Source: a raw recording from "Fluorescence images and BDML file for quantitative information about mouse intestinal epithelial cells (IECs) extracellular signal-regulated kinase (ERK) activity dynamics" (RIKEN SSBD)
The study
Mouse small-intestinal organoids expressing EKAREV-NLS, a nuclear FRET sensor of ERK activity, were imaged before and after EGFR and/or ErbB2 inhibitors. The set here holds only pre-drug baselines: one adenoma organoid and two normal organoids given the Wnt activator CHIR99021 for 24 h.

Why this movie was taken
It is the untreated baseline, before EGFR inhibitor, of an organoid in Matrigel from an Apc-delta716 mouse adenoma. No drug is added. The sensor was delivered by lentivirus, so some cells may lack it. Left, grey: sensor brightness (CFP+FRET), showing nuclei. Right: FRET/CFP ratio, blue (1.53, lower ERK activity) through cyan, green and yellow to red (2.82, higher), dimmed by brightness; this scale is specific to this movie. Top: maximum projection of 17 planes 4 µm apart, with the ratio from the brightest plane, so depths overlap. Bottom: plane 7 alone. Two-photon, 840 nm; 5 frames, 60 s apart, 0 to 4 min; 0.497 µm/pixel. Drift is not corrected, channel order is inferred, and colour outside nuclei does not report ERK.

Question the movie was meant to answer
Without drug, how does the FRET/CFP ratio compare between nuclei, and does it change in individual nuclei over 4 minutes?

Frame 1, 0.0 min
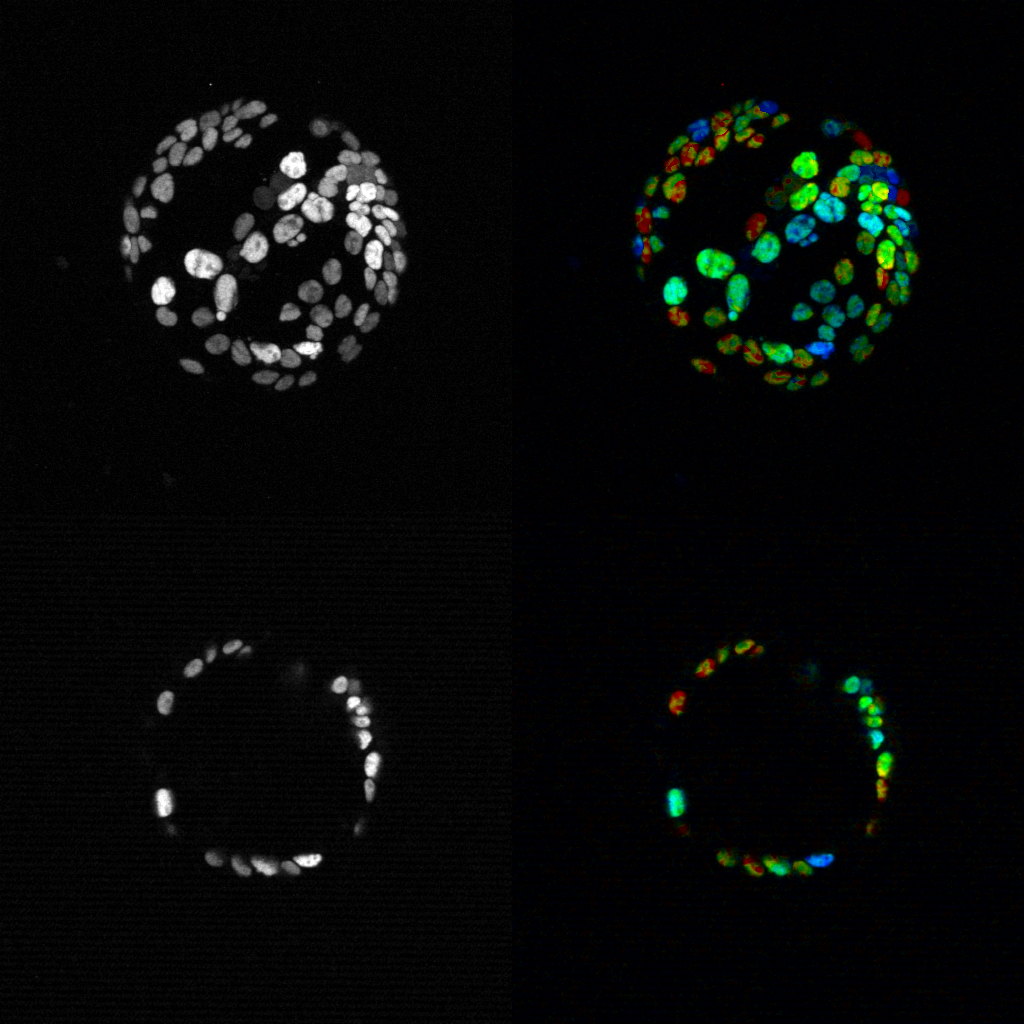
This adenoma organoid is a hollow epithelial cyst. Its cells have lost normal Apc function, so β-catenin signalling should stay on and favour proliferation; in other Apc-mutant cultures this gives rounded cysts instead of crypt-villus structures (PMC6534527). In plane 7 the nuclei form a single ring around an empty lumen. Gaps in the ring may hold cells without the lentiviral sensor.

In these cells EGFR and ErbB2 can drive Ras, Raf, MEK and then ERK. Active ERK phosphorylates EKAREV-NLS, which folds and raises FRET/CFP, and phosphatases reverse this. The baseline asks how much ERK activity differs between cells, and whether it changes within minutes, before EGFR is blocked.

At this moment ERK activity appears uneven, even between neighbours. In plane 7, one strongly expressing nucleus on the lower wall has a very low ratio (about 1.7) while nuclei close by read higher. Many upper-left rim nuclei read high, though a couple there read very low, and a group across the lower interior of the projection reads low. The cells may be at different points of ERK pulses or hold different steady levels; one frame cannot tell. Dim nuclei are often mottled, so weak signal probably adds noise.

Two places hold side-by-side cells with faint, even sensor and no nuclear outline: a faint rounded pair beside the bright interior nuclei, and a wider patch at the upper right. Such pairs could be sisters in late mitosis, or weak expressers. A few nuclei are large, and two have small satellite bodies, possibly micronuclei or fragments.

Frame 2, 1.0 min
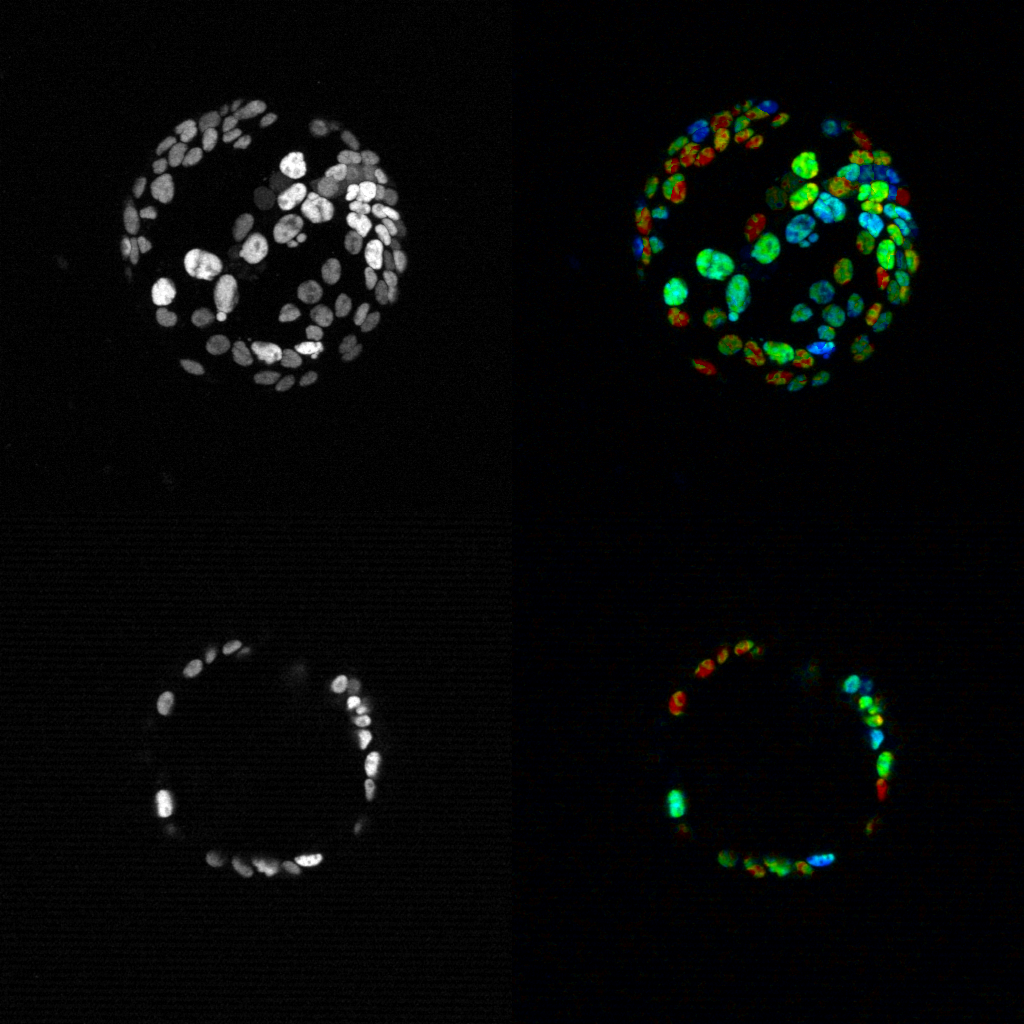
Some cells of this cyst are entering mitosis while others are leaving it. At the upper right, a strongly labelled nucleus dims and swells, and faint sensor now fills the cytoplasm beside it, so its nuclear envelope has probably begun to open. Right next to it, the diffuse patch seen at 0 min now holds two faint, rounded nuclei side by side. They are probably sister cells whose envelopes have re-formed, so that the NLS pulls the sensor back in.

Most other cells hold their ERK differences over this minute. The strongly expressing lower-wall nucleus still has a very low ratio, the interior group remains low, and many upper-left rim nuclei remain high. The contrasts are therefore not just frame-to-frame noise, and fit either steady cell-specific levels or pulses much longer than a minute; in other epithelia, ERK pulses often last ten minutes or more. A persistently low ratio could also come from a defective sensor, since lentiviral delivery can recombine FRET sensors (PMC4542544), so that nucleus is not certain to have low ERK.

Against this pattern, on the right wall in plane 7 a bright nucleus falls slightly, from about 2.3 to 2.2, while the dimmer one just below it rises from about 2.6 to 2.8, the top of the scale. Local changes in the kinase–phosphatase balance are possible, but noise could do the same.

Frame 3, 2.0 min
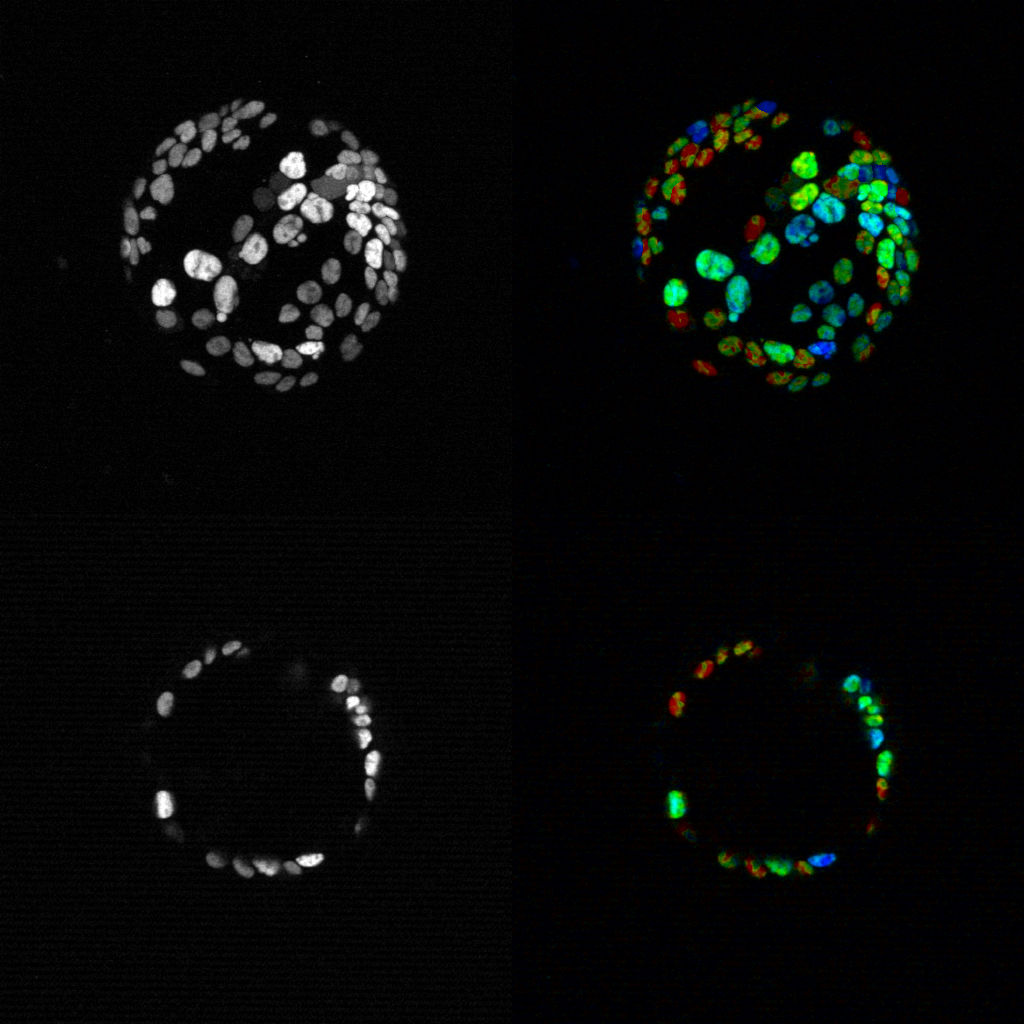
The upper-right cell has probably completed nuclear envelope breakdown. At 1.0 min its sensor was mainly in a round nucleus, with a faint spread beside it; now the nuclear outline is gone and a dimmer, even signal fills a larger angular area, probably the whole cell. Loss of the envelope would release the NLS-tagged sensor this quickly. An envelope rupture or early death could too, but no fragments appear. The mottled ratio there should not be read as ERK activity: the sensor is no longer nuclear, and Cdk1 might phosphorylate it in mitosis.

Beside it, the two new nuclei stand out more clearly from the sensor still left between them. Continued import into both at once supports the reading that these are sisters leaving mitosis, so the field holds both ends of division.

The nucleus just below the bright left-wall nucleus gains a faint halo, perhaps an early stage of envelope opening, and its ratio looks higher.

Elsewhere, ERK differences between cells persist. The dim right-wall nucleus that rose last minute drops back to about 2.6, so that brief rise may be noise.

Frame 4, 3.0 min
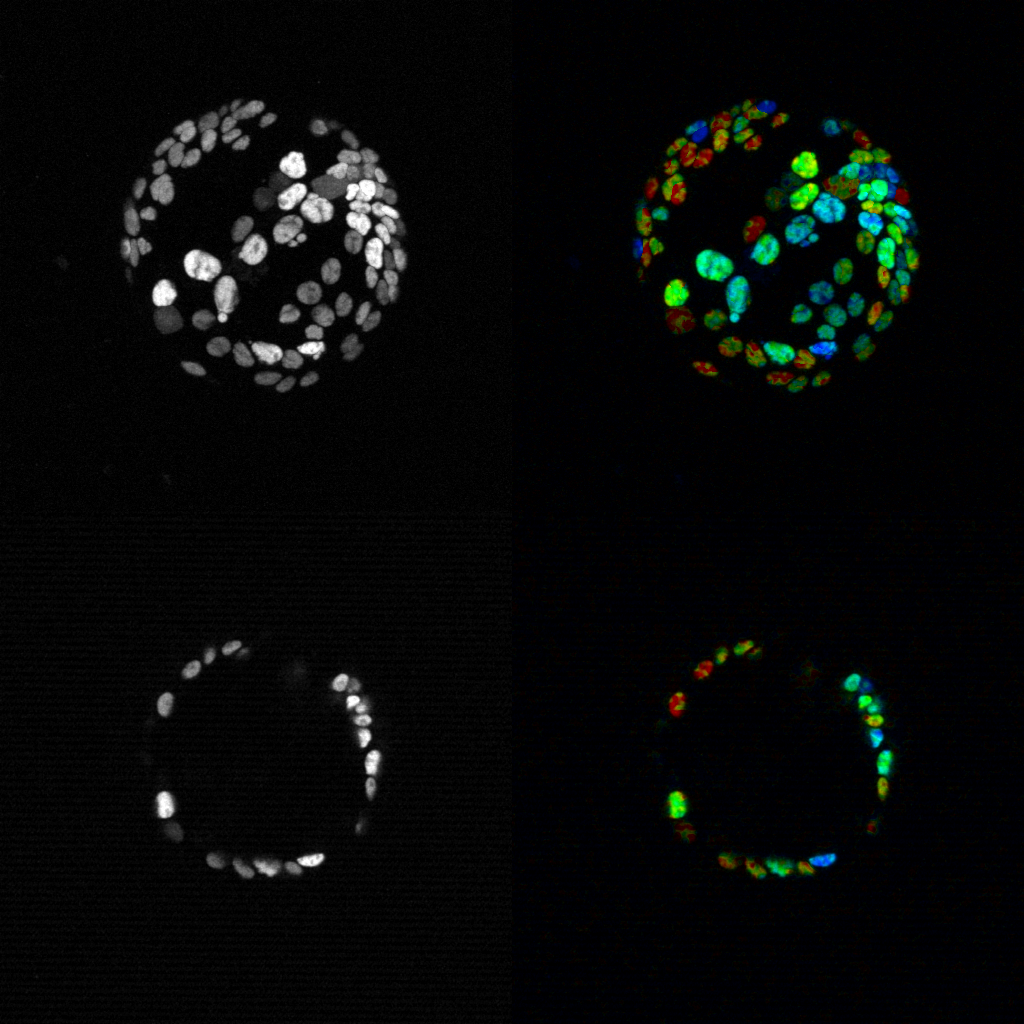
A second cell, just below the bright left-wall nucleus, now appears to enter mitosis. Its faint halo at 2.0 min was probably the first leakage: the compact nucleus has given way to a larger, rounded area of dimmer, fairly even signal, as expected when the nuclear envelope opens and the sensor dilutes into the cytoplasm. Its apparent ratio rise last minute should therefore not be counted as an ERK increase, since Cdk1 phosphorylation or the weaker signal could contribute. The upper-right cell remains diffuse with no nucleus re-formed, which fits continuing mitosis better than a brief envelope rupture.

At the same time, the faint rounded pair beside the bright interior nuclei starts to regain nuclei. In each cell, sensor begins to gather on the side facing away from its partner, where separated sister chromosomes would lie. This is probably a second pair of sisters leaving mitosis, alongside the upper-right pair, whose nuclei keep filling. Two entries and two exits in one small cyst point to active proliferation.

The bright left-wall nucleus reads higher, at about 2.2 after 2.1. Its ERK activity may be rising, but a focus shift as its neighbour rounds up could contribute; the projection mostly repeats plane 7 here, so it is not a separate check. Most other cells, including the low-ratio lower-wall nucleus and interior group, keep their earlier ERK differences.

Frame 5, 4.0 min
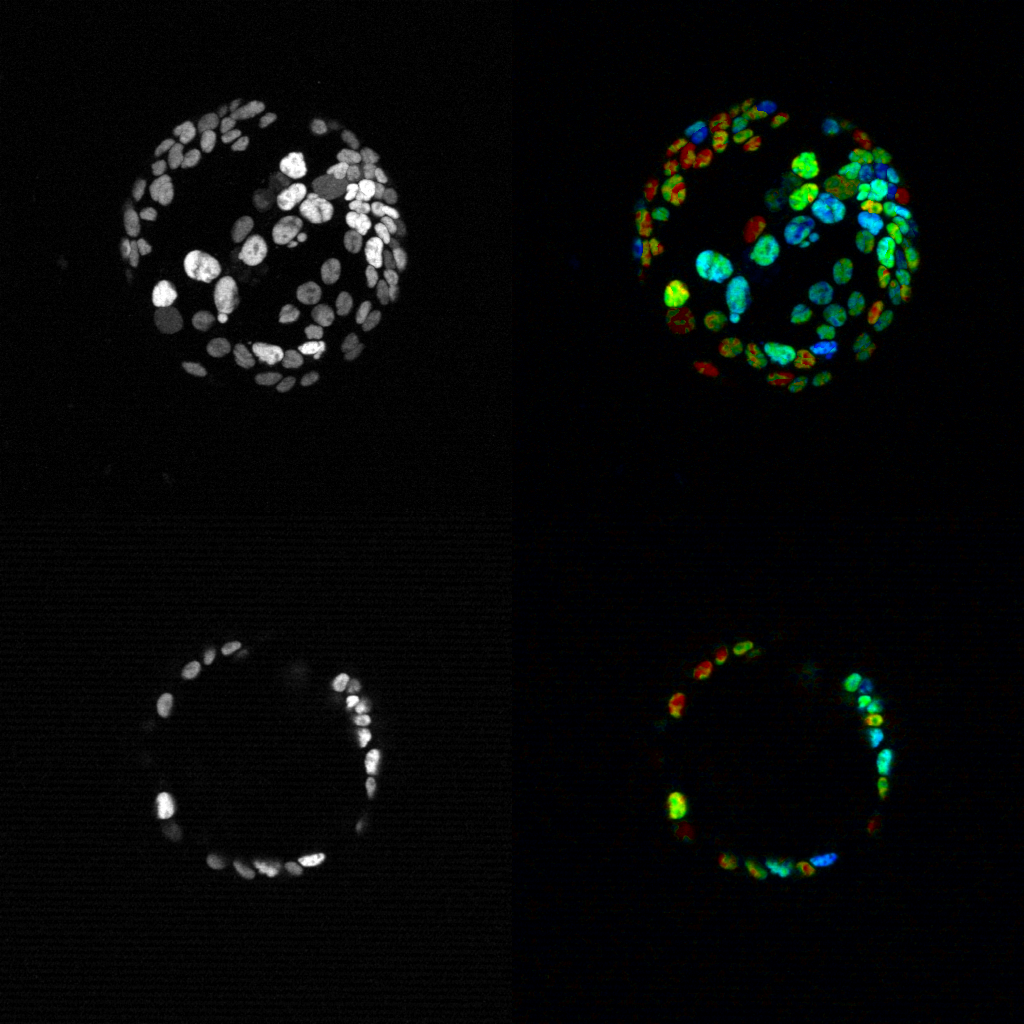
The faint interior pair now clearly rebuilds its nuclei: each cell has a compact nucleus at its outer side and dimmer cytoplasm toward its partner, as in sister cells at telophase resuming nuclear import. The upper-right sister nuclei fill further. Both cells that lost their envelopes earlier stay diffuse and undivided. The upper-right one reads lower than at 3.0 min, but with its sensor outside a nucleus this is not an ERK readout.

The strongly expressing left-wall cell is probably raising its ERK activity. Its nuclear ratio climbs again, to about 2.35 from 2.0 at the start, while its size and brightness in plane 7 barely change, so a focus shift is less likely. It touches the mitotic cell; in human colon monolayers dying cells activate ERK in neighbours (PMC9499537), but one pair cannot show that mitotic cells do so here.

ERK activity may be easing elsewhere. On the right wall in plane 7, the bright nucleus slips to about 1.9, and the dimmer one below has now fallen for three minutes, from about 2.8 to 2.3, too steadily for noise alone. A bright lower-wall nucleus also dips. The organoid-wide mean ratio and sensor brightness hardly change over the movie, so general bleaching is unlikely to explain these falls.

Overall, the adenoma cells keep most of their ERK differences for four minutes. Five frames are too few to separate slow pulses from steady levels.

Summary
This adenoma organoid is a hollow cyst of Apc-mutant cells, where β-catenin signalling should stay on and favour growth. EGFR and ErbB2 can drive Ras, Raf, MEK and ERK, and EKAREV-NLS reports the balance between ERK and phosphatases in each nucleus. From 0 min, cells read very different ratios: many upper-left nuclei stay high, while a lower interior group and one strongly expressing lower-wall nucleus stay low through 4.0 min.

A few nuclei drift steadily. The bright left-wall nucleus climbs, most clearly from 2.0 to 4.0 min. A bright right-wall nucleus and the large left interior nucleus decline across the movie, the dim right-wall nucleus falls from 1.0 min, and a bright lower-wall nucleus is lower by 4.0 min.

The cyst is dividing actively. Two cells lose their nuclear outline: one leaks sensor at 1.0 min and is diffuse by 2.0 min, the other shows a halo at 2.0 min and is diffuse by 3.0 min. Nuclear envelope breakdown at mitosis probably released their sensor, and neither divides by 4.0 min. Two neighbouring pairs do the reverse, regaining nuclei from diffuse signal: one at the upper right from 1.0 min, and a fainter interior pair from 3.0 min. They are probably sister cells leaving mitosis.

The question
The movie answers this partly. All five frames clearly show that ratios differ widely between nuclei, including touching neighbours in plane 7. Most of the ranking persists: across 50 tracked nuclei in the projection, the rank correlation between 0 and 4.0 min is about 0.9. Individual ratios can change. In plane 7 the left-wall nucleus rises from about 2.0 to 2.35, while the bright right-wall nucleus falls from about 2.3 to 1.9 and the dim one below it from about 2.8 at 1.0 min to 2.3. Typical minute-to-minute steps are only about 0.05, and the organoid-wide mean stays near 2.25, so uniform bleaching cannot explain changes in both directions. Real ERK change is likely in at least some cells, though uneven bleaching and focus still matter. Agreement between projection and plane 7 adds little, because the projection takes its ratio from the brightest plane. The brief rise of the dim right-wall nucleus at 1.0 min may be noise, but its later fall is sustained. Four minutes cannot separate slow pulses from steady levels, and sensor faults could mimic low ERK. Cells entering or leaving mitosis should be excluded.

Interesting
The rising left-wall nucleus touches a cell entering mitosis. Its steepest rise, from 2.0 to 4.0 min, coincides with the neighbour's envelope opening. Rounding or released EGFR ligand might activate ERK in neighbours, but this is one pair. Confidence is low. Imaging for hours with a chromatin marker, aligning neighbours to envelope breakdown, and adding a phosphosite-dead sensor, then an ADAM17 inhibitor, would test it.

The upper-right sisters read very low while the cell entering mitosis beside them reads higher. ERK may be low just after division, or Cdk1 may raise the signal on entry; inherited sensor differences could also do it. Confidence is low. Following daughters for an hour with the phosphosite-dead sensor would separate these.

A few interior nuclei are larger than the rest, the largest about 190 µm² against roughly 60–115 µm² for most of those measured, and two have satellite bodies that persist in every frame. They may be polyploid cells with micronuclei, or damaged cells. I am confident of the size, less of the cause, since overlap can mimic satellites. DNA content, lamin and γH2AX staining would help.

ERK levels look regional: much of the upper-left rim reads high, with a few very low nuclei among them, whereas the lower interior group reads low although its nuclei are also fairly dim, so weak signal alone does not explain the pattern. Cell state or local ligand could. Confidence is moderate. Phospho-ERK staining with lineage markers, and mapping ratios in every plane at matched brightness, would test it.

